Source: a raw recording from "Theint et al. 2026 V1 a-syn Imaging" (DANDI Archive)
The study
Lewy body dementias involve alpha-synuclein aggregates in cortical neurons and impaired visual perception. Thy1-jRGECO1a mice were injected in primary visual cortex (V1) with alpha-synuclein pre-formed fibrils, which seed aggregates, or a control solution, then imaged awake through a cranial window over the following months.

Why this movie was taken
It is one of many recordings of spontaneous and visually evoked activity, not chosen for what it shows. Awake, head-fixed mouse, upper layers of V1, 5 months after injection, facing a black screen with no visual stimulus; fibril or control injection is not stated. Two-photon imaging of jRGECO1a, a red calcium indicator that brightens when neurons and their processes fire; it does not report aggregates. Left: fluorescence, fixed contrast. Right: same field, dF/F over each pixel's 30th percentile in this clip, black 0% to white +60%; faint flickering grain is photon noise. 150 frames, 0 to 59.6 s, about 0.4 s apart, each averaging 4 raw frames (10 Hz), so fast events are blurred. Pixels 1.1 µm. Frames were rigidly aligned; motion in depth and bleaching are uncorrected. The clip is raw frames 2251-2850 of 3000.

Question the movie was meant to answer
What spontaneous activity, if any, occurs in this field, where and when?

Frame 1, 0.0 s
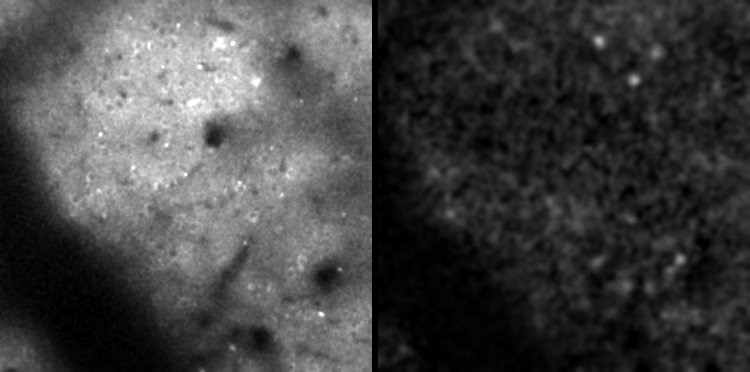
The movie looks into the upper layers of V1 in an awake mouse, where excitatory neurons carrying jRGECO1a send dendrites and axons through a dense neuropil. When a neuron fires, voltage-gated channels admit calcium, the indicator binds it and brightens. In Thy1-jRGECO1a lines the signal halves in only about 0.1 to 0.2 s once firing stops (PMC6181368), so a signal lasting seconds needs continued firing. The diffuse glow is probably this felt of fine processes, with bright puncta and small ring-like cell bodies whose nuclei exclude the indicator. The broad dark band is probably the shadow of a large surface vessel, and the smaller dark discs and streak are probably penetrating vessels and branches, so those areas can say little about activity.

With a black screen, any firing should come from ongoing cortical activity and the animal's internal state rather than from visual input. The clip asks whether that activity is sparse and local or shared across the network.

The clip does not open at rest: fluorescence over the whole field stands about 8% above its usual level. Shared input to the neuropil could do that, as could a brain movement that began before the clip. Three compact sites stand above this raised background in the upper part of the field, two of them over bright structures, with weaker ones in the lower part. They are probably individual cells or dendrites carrying raised calcium, but a single frame cannot show when they began.

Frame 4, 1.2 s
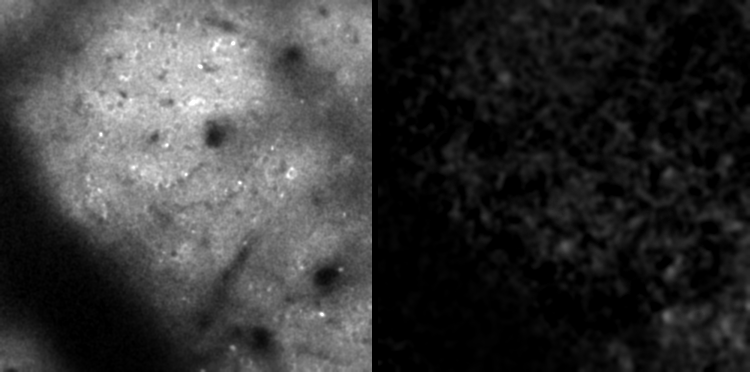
The raised state of the neuropil ends within this interval, while single cells give brief signals of their own. Field fluorescence eases from about 8% above its usual level to about 3% by 1.2 s, with the lower right corner staying highest. The three compact sites in the upper field weaken by 0.4 s and are nearly gone by 0.8 s. Another, a cell body right of centre, rises about 25% above its surroundings at 0.4 s and is mostly faded by 0.8 s. A site in the lower right is raised at 0.8 and 1.2 s. These staggered signals fit short bursts in separate neurons, since jRGECO1a in such mice can release calcium well within one 0.4 s sample.

A ring-like cell body sharpens right of centre while another lower down fades, and the oblique vessel shadow lengthens slightly, so the brain may also have shifted a little in depth. The fine anatomy as a whole changes no more than between ordinary samples, however, so movement probably adds only a little to these local signals. The sharpened cell shows little dF/F and is probably near its usual brightness.

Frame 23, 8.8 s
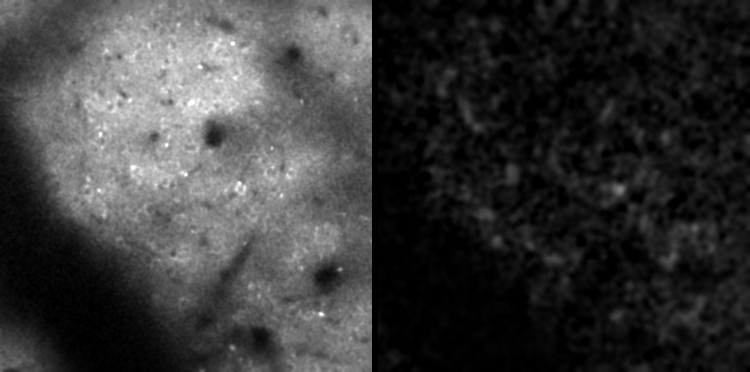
The network stays sparse, and one neuron in the lower right now gives the strongest local transient so far. Its cell body is raised at 5.2 s, peaks about 50% above its surroundings at 5.6 s, is weak at 6.0 s and then gone, while the tissue round it keeps its usual brightness and the bright punctum beside it stays in place. A rise and fall this brief, confined to one cell body, fits a burst of spikes whose calcium is then cleared. A second lower-right site gives a smaller signal at 2.8 s.

A ring-like cell body just below and left of the one that sharpened earlier is weakly raised at 2.4 s and again at 8.8 s, and a different site left of centre at 7.6 s. These are small enough that slight refocusing could account for part of them.

Neuropil fluorescence rises and falls by a few per cent across the whole field at once. It dips about 6% below its usual level at 8.0 s and stands about 4% above it by 8.8 s. Shared synaptic and dendritic activity could do this, since the fine anatomy barely changes, but a movement too small to alter that anatomy cannot be excluded.

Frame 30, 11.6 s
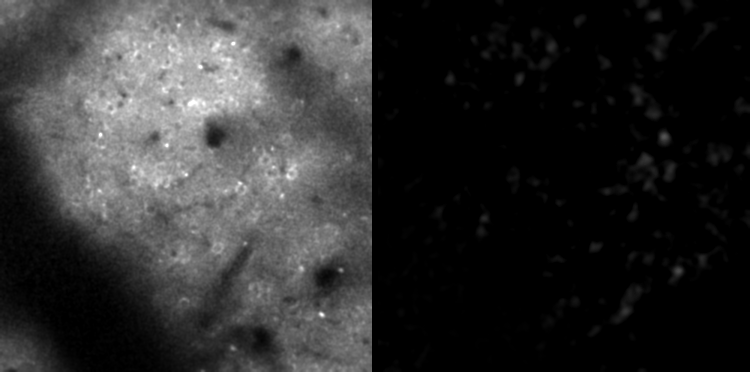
Three small sites now brighten out of step while the rest of the network stays low, a clear case of sparse, local firing. Left of centre, a compact site over a cluster of bright cells climbs through 9.6 s, holds at about 25% above its surroundings at 10.0 and 10.4 s, fades by 10.8 s and is lost by 11.6 s. A lower-right site jumps at 10.0 s to about 30%, then declines through 10.4, 10.8 and 11.2 s. A cell below centre follows, faint at 10.4 s, peaking at 10.8 s and weaker at 11.2 s. Fast rises followed by decline over about a second fit calcium entering during brief spiking and then being cleared in separate neurons.

The neuropil also changes as a whole. It builds over three samples from 10.0 to 11.2 s, most on the right, where it reaches 8 to 10%, then drops below baseline everywhere at 11.6 s. jRGECO1a in these mice is fast enough for shared activity to fade within one sample (half-decay 0.1 to 0.2 s, PMC6181368), so an abrupt drop does not by itself point to movement. Some rings and puncta are slightly clearer at 11.6 s, so a small depth shift could contribute, and the scattered weak signals of that sample remain unproven.

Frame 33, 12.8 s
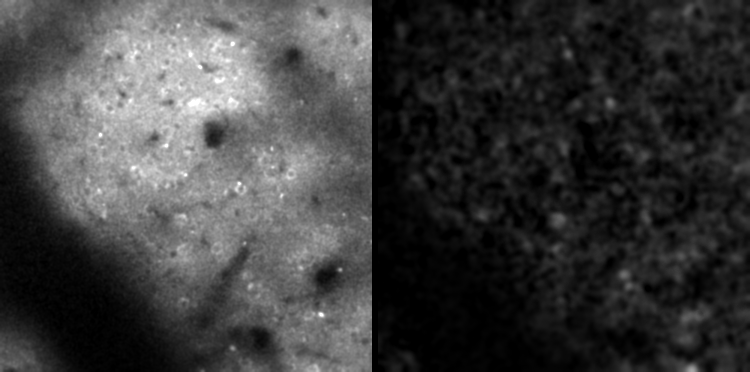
The neuropil recovers from the 11.6 s dip across nearly the whole field, climbing over three samples from about 3% below to about 6% above its usual level by 12.8 s, most at the far right and in the lower right. There is no origin or spreading front. Shared synaptic input would fit, and the fine anatomy changes no more than usual over these samples, so there is little sign of the tissue moving through the focal plane. Even so, a movement too small to detect cannot be excluded, and this stays an uncertain reading.

The best candidate for local firing is a compact cell body just below centre: it stands out nearly 20% above its surroundings at 12.4 s and persists, slightly weaker, at 12.8 s. Its calcium is probably clearing after a brief burst. A smaller site below it fades over those two frames. A close pair in the lower right is weakly raised at 12.8 s, and a site at the bottom edge of the field is clearer, but the edge cuts it off.

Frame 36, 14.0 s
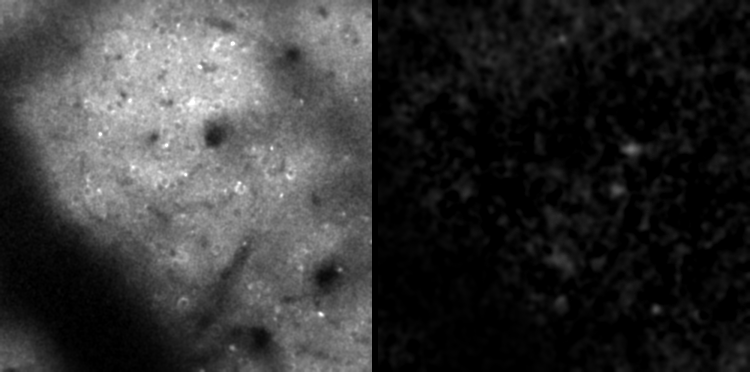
The network stays quiet, and the field-wide rise at 12.8 s does not last. Most neuropil is near its usual level by 13.2 s, with a weak patch lingering in the lower right corner until about 13.6 s. Shared input ending would look like this, because the indicator in these mice loses its signal well within one sample, and a slight movement in depth is the alternative. The fine anatomy does not separate the two.

The compact cell below centre has lost its signal by 13.2 s. Clearance that fast is expected of jRGECO1a after a brief burst, so the loss does not count against firing there. The close pair in the lower right is also gone or very weak by 13.6 s.

At 14.0 s, two sites right of centre stand out against the low background. The lower one lies over the ring-like cell raised at 2.4 and 8.8 s, so that neuron may be firing intermittently. The upper is the stronger, about 20% above its surroundings, has no clear cell body beneath it and could be a dendrite. Both appear only at the end of this interval, so their duration is not yet known.

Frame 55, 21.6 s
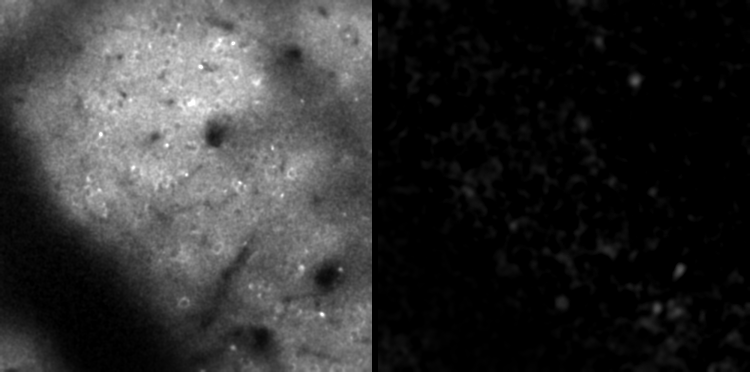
Against a mostly quiet network, one neuron just below centre gives the most sustained local signal so far. Its compact body, the cell raised at 12.4 s, is raised again from 14.4 s, builds to nearly 30% above its surroundings at 17.2 to 18.0 s, weakens at 18.4 s and is lost by 19.2 s. Neuropil is low through 17.2 s and rises by about 5% only at 18.0 s, so the cell does not simply follow its background. Because jRGECO1a clears within a fraction of a second, about four seconds of signal needs repeated spiking, unless slow drift into focus supplies part of it.

Of the pair at 14.0 s, the upper site persists, peaking at 14.4 s at about 25% and still weakly raised at 15.2 s, which favours real activity. In the lower right, a site near a vessel peaks at 15.6 s, and an elongated patch beside the oblique vessel shadow appears at 18.4 s, perhaps a dendrite or a small shift of that shadow. The field is near or below baseline at 19.2 and 20.4 s; at 21.6 s an upper site and an elongated lower-right one stand out over newly bright structures, their origin still unproven.

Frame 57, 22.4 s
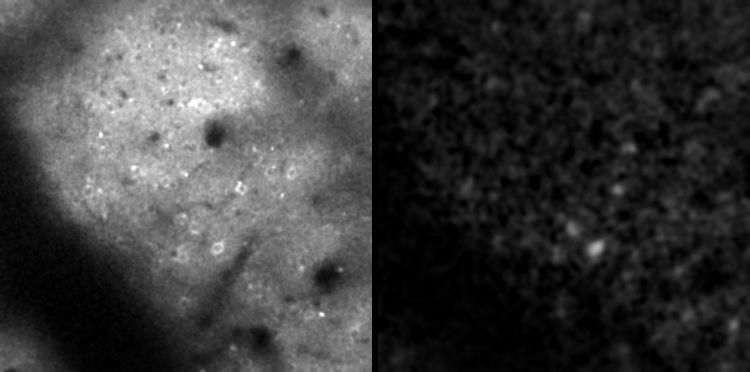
A small group of neurons around and below the centre of this field brightens in staggered order. A ring-like cell just right of centre, probably the one raised at 2.4 and 8.8 s, stands out at 22.0 s and is slightly weaker at 22.4 s, though its ring remains clear. A cell below it is moderate at 22.0 s and reaches about 30% above its surroundings at 22.4 s, when a neighbour to its upper left also stands out. Brief, offset spiking in nearby neurons fits well, and the lower cell rises far beyond the field-wide increase of about 6% at 22.4 s, so movement cannot easily explain it.

That even rise covers the whole field, with no origin or front. Several rings near these cells look clearer at 22.4 s and one farther down dims, which could be a small change in depth or those cells' own calcium. The oblique vessel shadow keeps its width and contrast. Shared input to the neuropil is therefore at least as likely as a depth shift. The two sites raised at 21.6 s are gone by 22.0 s, as brief activity or brief refocusing would allow.

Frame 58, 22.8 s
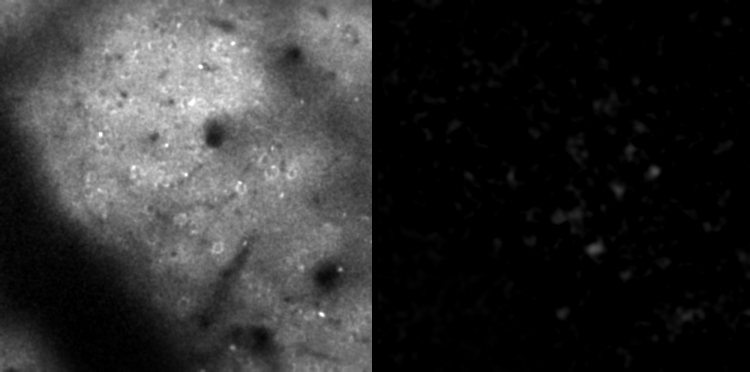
The network falls back to its quiet state within one sample, and brief shared activity ending explains this at least as well as tissue shifting in depth. From 22.4 to 22.8 s the neuropil drops from about 5% above to slightly below its usual level almost everywhere. jRGECO1a in Thy1 mice halves its signal in 0.1 to 0.2 s after firing stops (PMC6181368), so such a drop is within its reach, and neither the fine anatomy nor the oblique vessel shadow changes more than usual.

The cell below centre, strongest at 22.4 s, still stands out at about half that strength, and its ring remains visible. A signal that rises at 22.0 s, peaks at 22.4 s and is fading now, against a background that goes up and down around it, fits a brief burst whose calcium is being cleared. Its upper-left neighbour loses its distinct signal, and the ring-like cell just right of centre stays weakly raised.

A cell farther right newly stands out, weakly. Its ring also looks sharper, so refocusing or slight firing could both explain it.

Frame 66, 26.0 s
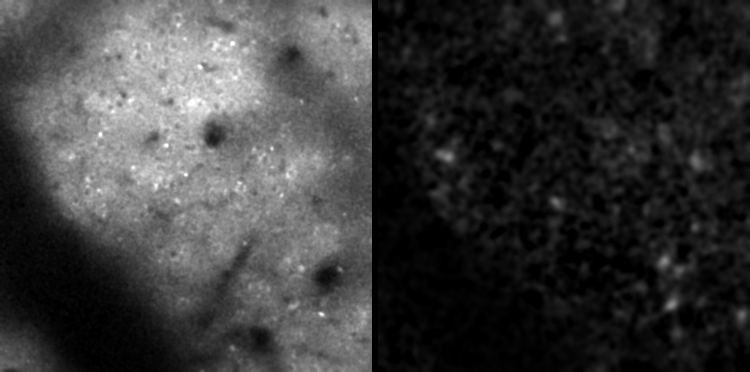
The network stays mostly quiet until 24.4 s, when the only notable signals are local. In the lower right a compact site, weak at 23.2 s, holds at about 20% above its surroundings at 23.6 and 24.0 s and is dimmer at 24.4 s, alongside an elongated patch visible from 23.6 to 24.4 s against low neuropil. A firing neuron with a calcium-loaded dendrite or axon bundle would fit, though the patch runs alongside the oblique vessel shadow, so a small vessel shift could also produce it. A site far to the left, near the large vessel shadow, is raised at 23.6 and 24.0 s.

From 24.8 s the neuropil rises by a few per cent across most of the field and stays up to 26.0 s, longer than the brief rise at 22.4 s, with no origin or front. The fine anatomy changes no more than usual meanwhile, so shared synaptic input is at least as likely as a depth shift. A site at far right strengthens from 25.6 to 26.0 s, possibly local firing. At 26.0 s others stand out on the left and, most strongly, in the lower right, but one sample cannot show how long they last.

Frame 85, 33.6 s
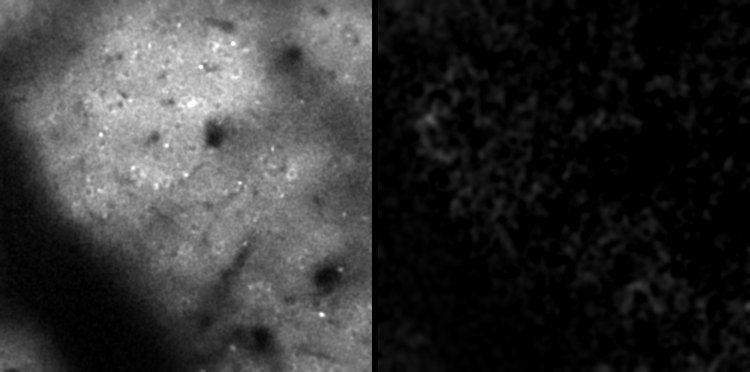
The network is quiet again by 33.6 s, after several neurons give local signals of different durations. The strongest belongs to a ring-like cell body cut by the far-right border: it builds from 30.8 s, stands out at 31.6 and 32.0 s and fades by 33.6 s, while a steady punctum nearby keeps its place and brightness. That fits a burst followed by clearance. A lower-right site peaks at 27.2 s at over 30% and has halved by 28.0 s, another likely burst. The left site seen at 26.0 s stays raised until 28.8 s, and one of the lower-right sites until about 29.2 s.

A ring-like cell farther down the left side is raised in most samples from 26.8 to 32.8 s, even when most neuropil falls towards baseline at 32.4 s, and is lost at 33.6 s. Sustained or repeated spiking would fit, but its ring is clear while it is raised and fades with it, so slow drift into focus could contribute. A compact site below centre is raised from 29.6 to 31.6 s, with two peaks about 0.8 s apart.

Neuropil rises broadly around 29.2 to 29.6 s, most to the right of centre. With little change in the fine anatomy, local synaptic activity there is a reasonable explanation, though refocusing may add to it.

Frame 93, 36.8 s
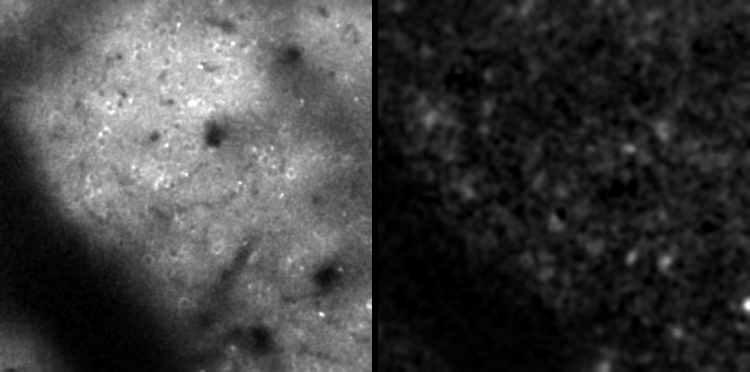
The network starts quiet, with several small sites brightening out of step. In the left part of the field, two sites beside the large vessel shadow are raised between 34.0 and 34.8 s, one about 25% above its surroundings, while neuropil stays low. Brief firing in separate neurons would fit, and neither is the lower-left cell active until 32.8 s, which returns strongly at 36.4 s. A cell below centre, the one that peaked at 22.4 s, is weakly raised at 35.6 s, and another ring-like cell on the left stands out at 36.4 s.

By 36.8 s neuropil is about 6% above its usual level across nearly the whole field, after a fainter rise that began at 35.6 s. Shared synaptic input fits the even rise and the unusual number of single cells active with it. The fine anatomy changes no more than usual, so a depth shift is possible but not shown.

The strongest signal is the ring-like cell at the far-right border, active at 32.0 s, which brightens again at 36.4 s and much more at 36.8 s. Steady puncta near it do not move, so a vigorous burst is more likely than the cell sliding into view.

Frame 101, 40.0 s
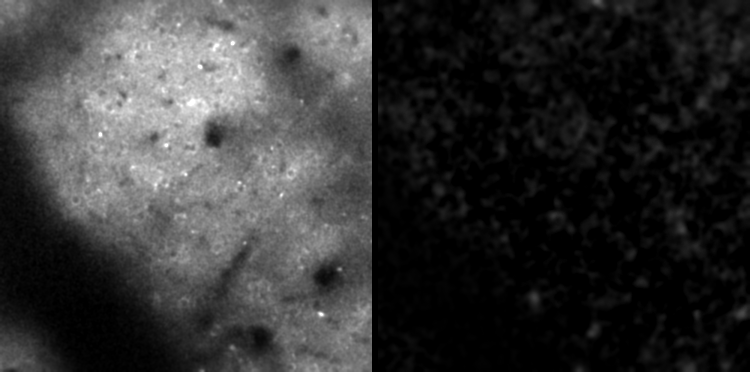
One neuron right of centre now gives the clearest calcium transient so far. This pyramid-shaped cell body, the one that flashed at 0.4 s, begins to rise at 37.6 s, jumps to about 45% above its surroundings at 38.0 s, then declines through 38.4, 38.8 and 39.2 s, with a small second rise at 39.6 s, and has nearly faded by 40.0 s. A ring just below it stays clear throughout and shows no such change, so defocus cannot explain it. Calcium entering in a burst, then being cleared while a few more spikes follow, fits. A separate site just above it at 36.8 to 37.6 s is probably a neighbour.

The far-right border cell fades steadily from 37.2 to 38.4 s, as calcium clearance would predict. In the lower right, one cell is raised at 36.8 and 37.2 s, and another reaches nearly 40% at 38.4 and 38.8 s and is gone by 40.0 s. A cell in the upper right is raised from 38.4 to 39.2 s. These signals overlap while the neuropil stays several per cent up, so several neurons share an active spell without firing in step. By 40.0 s the neuropil is back near baseline and the spell is over.

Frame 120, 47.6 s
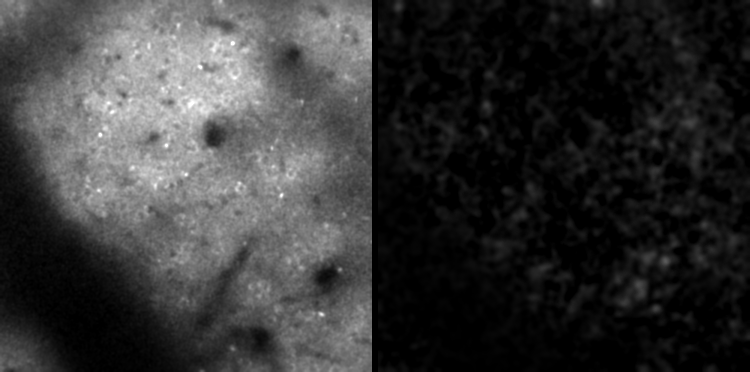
The network stays low, with a succession of single cells brightening mostly for a second or two. The pyramid-shaped cell right of centre fires again, more weakly: it climbs from 40.8 s to about 23% above its surroundings at 41.6 s and is down by 42.0 s. In the lower right, a cell beside the persistent bright punctum gives brief signals at 42.0 and 46.8 s. Another, between that punctum and the penetrating vessel, is raised from 44.4 s and peaks sharply at 46.0 s at about 36%. Fast peaks that decline over one or two samples fit short bursts in separate neurons.

Closer to the oblique vessel, a compact site hovers only 10 to 15% up between 43.6 and 47.6 s, dropping out in some samples. Intermittent weak firing would fit, but it is too small to separate from slight refocusing. Just below it, a diffuse patch over a cluster of ring-like cells comes and goes, perhaps several cells or their shared neuropil.

A cell near the lower end of the oblique vessel stands out at 42.4 s, when its ring is bright, and one on the left is raised from 43.6 to 44.8 s. Faint neuropil changes of a few per cent have no consistent direction, so nothing shows a travelling wave.

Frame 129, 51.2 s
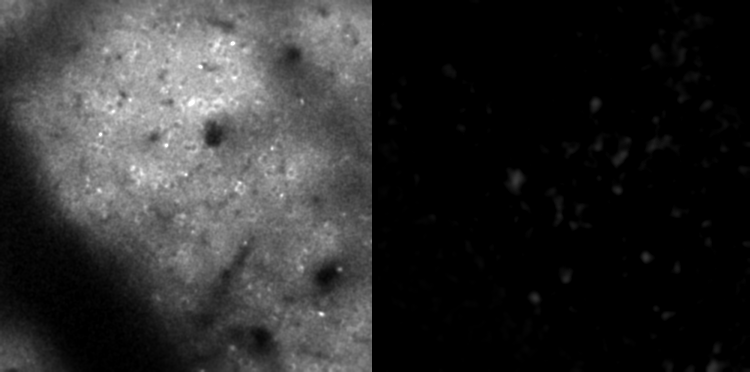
The network stays sparse, with local signals passing from one neuron to another. The strongest again belongs to the pyramid-shaped cell right of centre: raised at 48.8 s, it reaches about 36% above its surroundings at 49.2 s and is almost back by 49.6 s, while the ring below it stays steady. A brief burst, cleared within a sample, fits well, and this neuron keeps returning.

In the lower right, the patch over the cluster of ring-like cells condenses at 48.0 s into one compact site, which weakens by 48.8 s. A cell near the penetrating vessel, the one that peaked at 46.0 s, is raised again from 49.2 to 50.0 s. Two cells on the left stand out at 48.0 s and fade over the next second. A ring-like cell just below and left of centre is moderately raised from 49.2 to 50.4 s, then lost. A site above the central penetrating vessel is raised from 50.0 to 50.8 s and persists faintly.

Neuropil rises about 5% from 48.8 to 49.6 s across the field, sinks again, and falls below baseline at 51.2 s. The fine anatomy and the oblique vessel keep their usual appearance at that drop, so a lull in shared input is at least as likely as a depth shift. A cell left of centre stands out against it, only in this sample.

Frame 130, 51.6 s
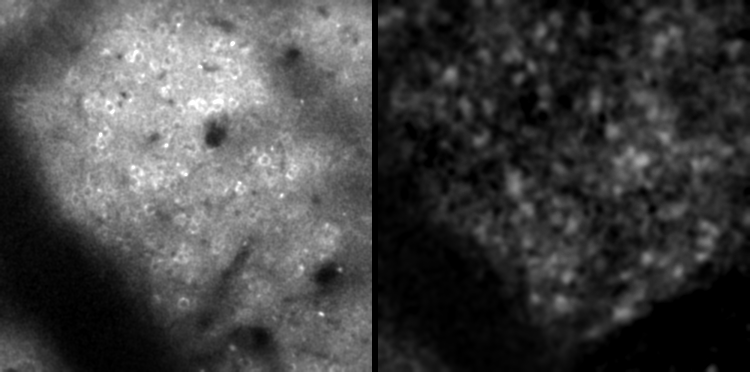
Neuropil and cell bodies brighten almost everywhere within one sample, and this time the tissue has clearly moved to a different depth. From 51.2 to 51.6 s fluorescence over most of the field climbs from about 4% below its usual level to about 9% above, in a patchy way. Ring-like cell bodies and puncta sharpen across the field, and its fine anatomy departs further from that of neighbouring samples than anywhere else in the clip so far. Many signals are cell-sized, as expected when cell bodies come into focus, though shared synaptic input or firing in several neurons, perhaps as the animal moved, cannot be excluded.

Tissue in the lower right corner stays below baseline beyond a nearly straight, slanting edge. Neuronal activity would rarely stop along such a line; a local tilt or a shifting vessel shadow is more likely.

The brightest group lies right of centre, over rings that have just sharpened, so its firing is unproven. The cell left of centre stays raised into this second sample, making a burst there slightly more plausible, but it now sits in a raised background.

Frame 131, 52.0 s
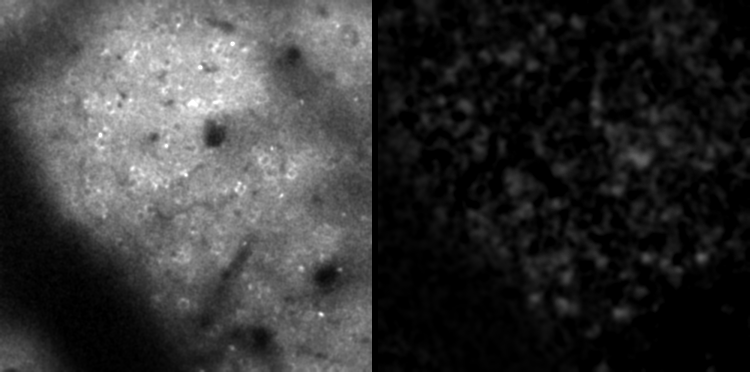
The widespread brightening ends within one sample, although the tissue has not returned to its earlier depth. From 51.6 to 52.0 s, neuropil and cell bodies fall from about 9% to about 2% above their usual level almost everywhere, with the lower right corner still below baseline behind the same slanting edge. The fine anatomy still resembles that at 51.6 s, so a return through the focal plane does not explain the whole fall. jRGECO1a in these mice loses half its signal in 0.1 to 0.2 s (PMC6181368), so brief shared activity ending could account for part of it, alongside partial defocus: many ring-like cell bodies are less crisp, and a thin, dark, branching line, probably a small vessel, becomes clear just below and left of centre.

The group right of centre shrinks to a weak remnant, and its rings are less distinct, so firing there remains unproven. The cell left of centre is reduced to a faint patch. A few compact sites in the lower right remain weakly raised, and could be neurons with residual calcium.

A thin line of weak signal runs up from the central penetrating vessel, at the site raised since 50.0 s. It could be a dendrite, but a shifting vessel edge would look similar.

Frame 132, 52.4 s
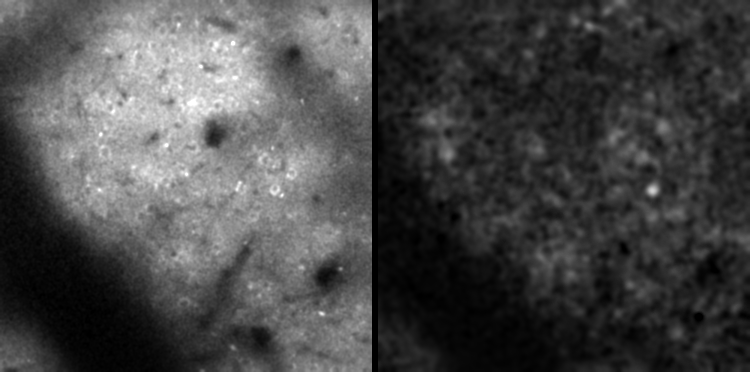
The whole field brightens again, to its highest level in the clip so far, and one neuron right of centre fires well above it. From 52.0 to 52.4 s the neuropil climbs from about 2% to about 10% above its usual level, evenly and without an origin, and the lower right corner rises with it. The fine anatomy changes sharply over the same step, and the thin branching vessel fades, so the tissue has moved in depth once more. The rise is even rather than patchy, and persistent puncta and rings do not sharpen as they did at 51.6 s, so shared input to the neuropil, perhaps tied to the animal's movement, is a good candidate for part of it.

The ring-like cell goes from no distinct signal to about 30% above its surroundings, and it stands out far more than the rings beside it, while a bright punctum touching it does not change. That is better explained by a burst of spikes loading its cell body with calcium than by refocusing, although movement at this moment keeps some doubt.

The compact lower-right sites lose their distinct signals. The thin line above the central penetrating vessel also disappears, which favours a shifting vessel edge over an active dendrite, though quick calcium clearance would look the same.

